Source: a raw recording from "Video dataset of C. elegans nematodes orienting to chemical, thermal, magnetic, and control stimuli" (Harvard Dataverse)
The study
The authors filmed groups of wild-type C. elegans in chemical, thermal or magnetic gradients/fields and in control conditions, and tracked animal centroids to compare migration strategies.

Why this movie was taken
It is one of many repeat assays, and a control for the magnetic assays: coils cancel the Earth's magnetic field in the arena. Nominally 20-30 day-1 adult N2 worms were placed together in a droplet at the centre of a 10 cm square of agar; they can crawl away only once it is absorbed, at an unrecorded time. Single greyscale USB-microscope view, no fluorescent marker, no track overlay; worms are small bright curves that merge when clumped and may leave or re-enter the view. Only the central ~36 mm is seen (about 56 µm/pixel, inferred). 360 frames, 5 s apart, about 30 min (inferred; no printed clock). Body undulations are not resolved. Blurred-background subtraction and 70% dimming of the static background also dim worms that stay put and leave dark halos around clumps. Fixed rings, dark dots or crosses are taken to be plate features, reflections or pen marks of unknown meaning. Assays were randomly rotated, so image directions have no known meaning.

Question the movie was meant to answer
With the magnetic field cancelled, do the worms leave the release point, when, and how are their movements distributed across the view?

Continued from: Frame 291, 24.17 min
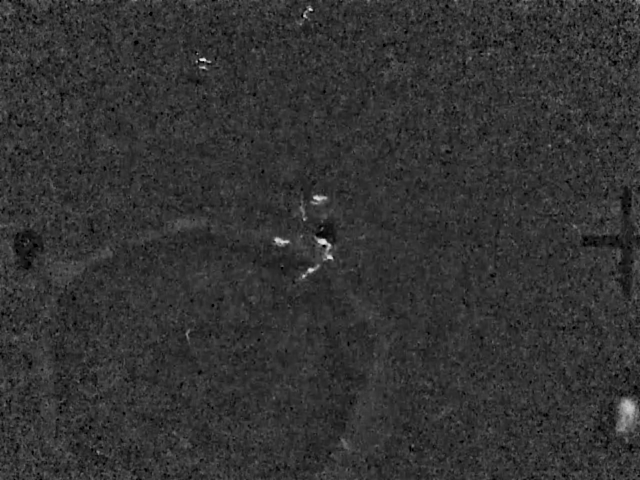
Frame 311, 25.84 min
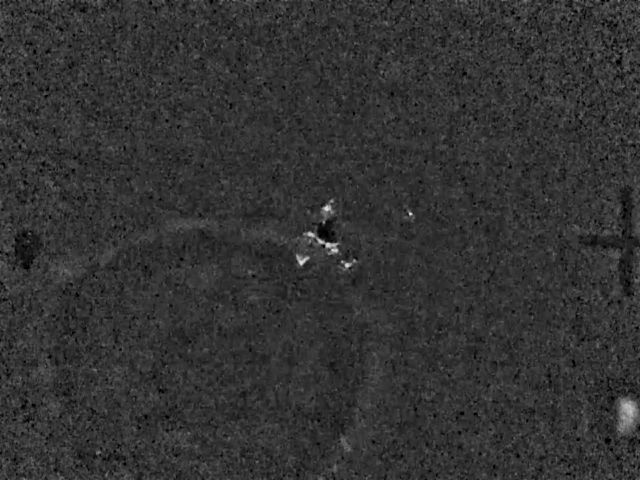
The release-site group holds its animals while the few free worms make long runs, so the distant population falls further. One worm about 9.5 mm out, probably the one that had been lingering, swings around the group at about 0.3 mm/s, as expected if it switched from local turning back to a forward run. By 24.75 min it lies near a slower worm, and their identities could swap there. One then runs in from about 9 to 5 mm at 0.25 mm/s, but curves past the group at roughly constant distance through 25.84 min instead of joining. The other goes outward at 0.15-0.2 mm/s to about 17 mm, then vanishes, so it probably left the view. A third was already near the edge at 24.17 min and probably left too.

No worm clearly departs from the core, which tightens from chains over 4 mm across into a band about 2 mm wide, then loosens. The band curves around the release spot, which processing keeps dark, so it need not be a true ring of worms. By now a weak contact cue or persistent turning seems likelier than liquid. The single clear traveller offers no test of directional bias.

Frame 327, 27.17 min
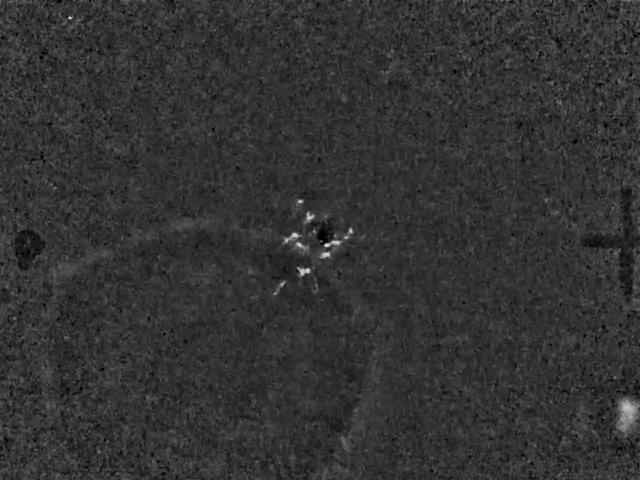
The remaining worms keep cycling between spreading and regathering, even though they have been able to leave for over ten minutes. The lone traveller curved on around the group from about 5 mm, still near 0.3 mm/s, was 3 mm out on the next flank at 26.09 min and merged with the group by 26.17 min. A different body reached 3.5 mm out at 26.25 min, but none stood clearly apart by 26.50. The group then loosened again, and by 27.17 min roughly eight to ten worm-sized pieces lie scattered over about 5 mm, the farthest near 4 mm. Frequent reversals and turns, perhaps with attraction to neighbours or moisture, could keep them local.

Meanwhile, a worm enters from beyond the view at 26.50 min, about 21 mm from the group. It comes in at about 0.16 mm/s, slows, then swings onto a path around the group at 0.22 mm/s, staying near 18-19 mm. It may be an earlier leaver, so worms beyond the view are not necessarily lost to the assay. Neither the return nor this path shows a shared heading.

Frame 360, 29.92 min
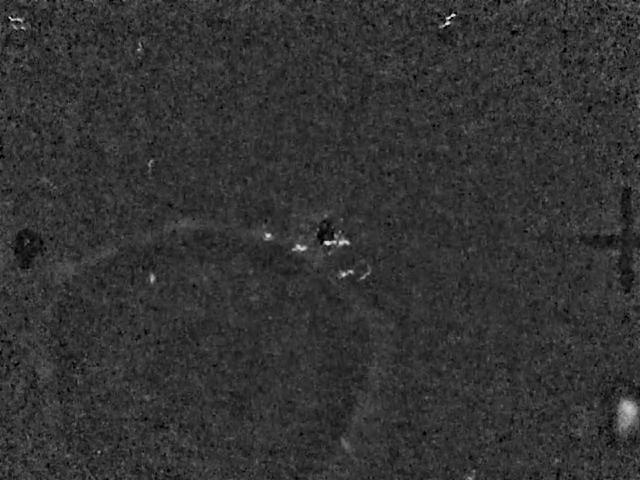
The remaining group is now feeding a late wave of departures, which weakens the earlier view that it was holding its animals. From eight to ten pieces at 27.17 min, the release site thins to about five within roughly 4 mm, while about six bodies now lie 10-21 mm out. Resting worms may be dimmed, so the thinning could be overstated.

Bodies 4-5 mm out at 27.67-27.75 min lead into runs on three flanks. One reaches 12 mm by 28.58, turns about there for half a minute, and is about 15 mm out by 29.42. A second gets to 10-11 mm but heads back in, and a third runs out of view at about 28.6 min. Two later leavers follow: one goes from 7 to 11 mm and then swings around the group, while another runs at about 0.2 mm/s from 6 to 12 mm and steers without slowing. Longer runs with fewer turns fit the switch from local to wider search reported about 15 min after removal from food (PMC4358340), though fewer contacts could also ease release.

Not every distant body is a fresh departure: one near 20 mm entered from beyond the view at 29.33 min, and one at the opposite edge also came in from outside. Most distant worms share one half, but with favoured flanks changing throughout, these waves establish no stable heading.

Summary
*C. elegans* adults crawl by passing dorsoventral bends along body-wall muscle, while command interneurons switch them between forward runs, reversals and turns. From 0 to about 9.7 min, the worms stayed in one mass about 1-2 mm wide that repeatedly pushed out arms and drew them back; one body stood 1.5-2 mm out at 4.83-5.58 min and then rejoined. Residual liquid probably held them by surface tension. The first worm left at about 9.7 min, crawled to 14 mm by 10.75 min and was back at the group by about 11.75 min. A second left at about 11.3 min, reached 13 mm and had returned by 13.42 min.

Release became general from about 15.75-16.59 min, when several worms crawled off at 0.2-0.3 mm/s. Some left the view after about 16.2 min, others steered around the group or came back, and a few re-entered from beyond the view (20.5, 21.83, 26.50, 29.33 min). Departures came in small waves on changing flanks, and the remaining worms alternately scattered and regathered. In a late wave, about six bodies were 10-21 mm out by 29.92 min, at least two of them re-entrants, with about five left near the release point.

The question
The movie answers this partly. Worms do leave the release point with the field cancelled: isolated excursions begin at about 9.7 min, and several leave together from 15.75-16.59 min. Timing reflects droplet absorption as well as behaviour, and absorption was not recorded; in another no-field recording worms are already several millimetres out in the first frame. Distribution is patchy. Distant worms lie mainly on one side at 16.75 min, largely on another by 19.67 min, and on a different flank at 22.50 min, while many animals remain within 2-4 mm. At 29.92 min most distant worms share one half. No heading stayed favoured, but circling paths, uncertain identities, few simultaneous travellers, exits and re-entries prevent a test of uniformity. One control cannot show whether magnetic cues matter.

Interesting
1. Worms return from 5-14 mm away, beyond any liquid's pull (10.75-11.75, 12.75-13.25, 16.75-17.17, 20.83-21.7, 23.1-23.9 min). They may follow secreted chemicals, moisture or their own turning bias. The approaches are well supported; attraction is a guess, and one worm came within 3 mm at 23.00 min and ran out again. Some ascarosides attract hermaphrodites (PMC3254649), while pheromone usually repels them at first (PMC5543152). Compare return rates with simulated random paths, with an empty wetted spot, and in ascaroside-deficient *daf-22* mutants.

2. The release-site worms repeatedly scatter and regather, long after others can leave. This could reflect contact-dependent slowing, residual moisture or area-restricted search. I am confident of the cycling, not the cause. Ring-like shapes there (22.00, about 25 min) surround a spot that processing keeps dark, so they may not be real rings. Vary worm number and drying time, and film at higher magnification.

3. Departures cluster in waves with shifting flanks (16.59, 19.17, 20.59-22.00, 27.67-29.50 min), sometimes with followers. Worms could trail neighbours or be released by loss of contact. Confidence is low, since chance can make clusters and circling or re-entering worms add to them. Track marked individuals and compare departure intervals and headings with independent release across all repeats.

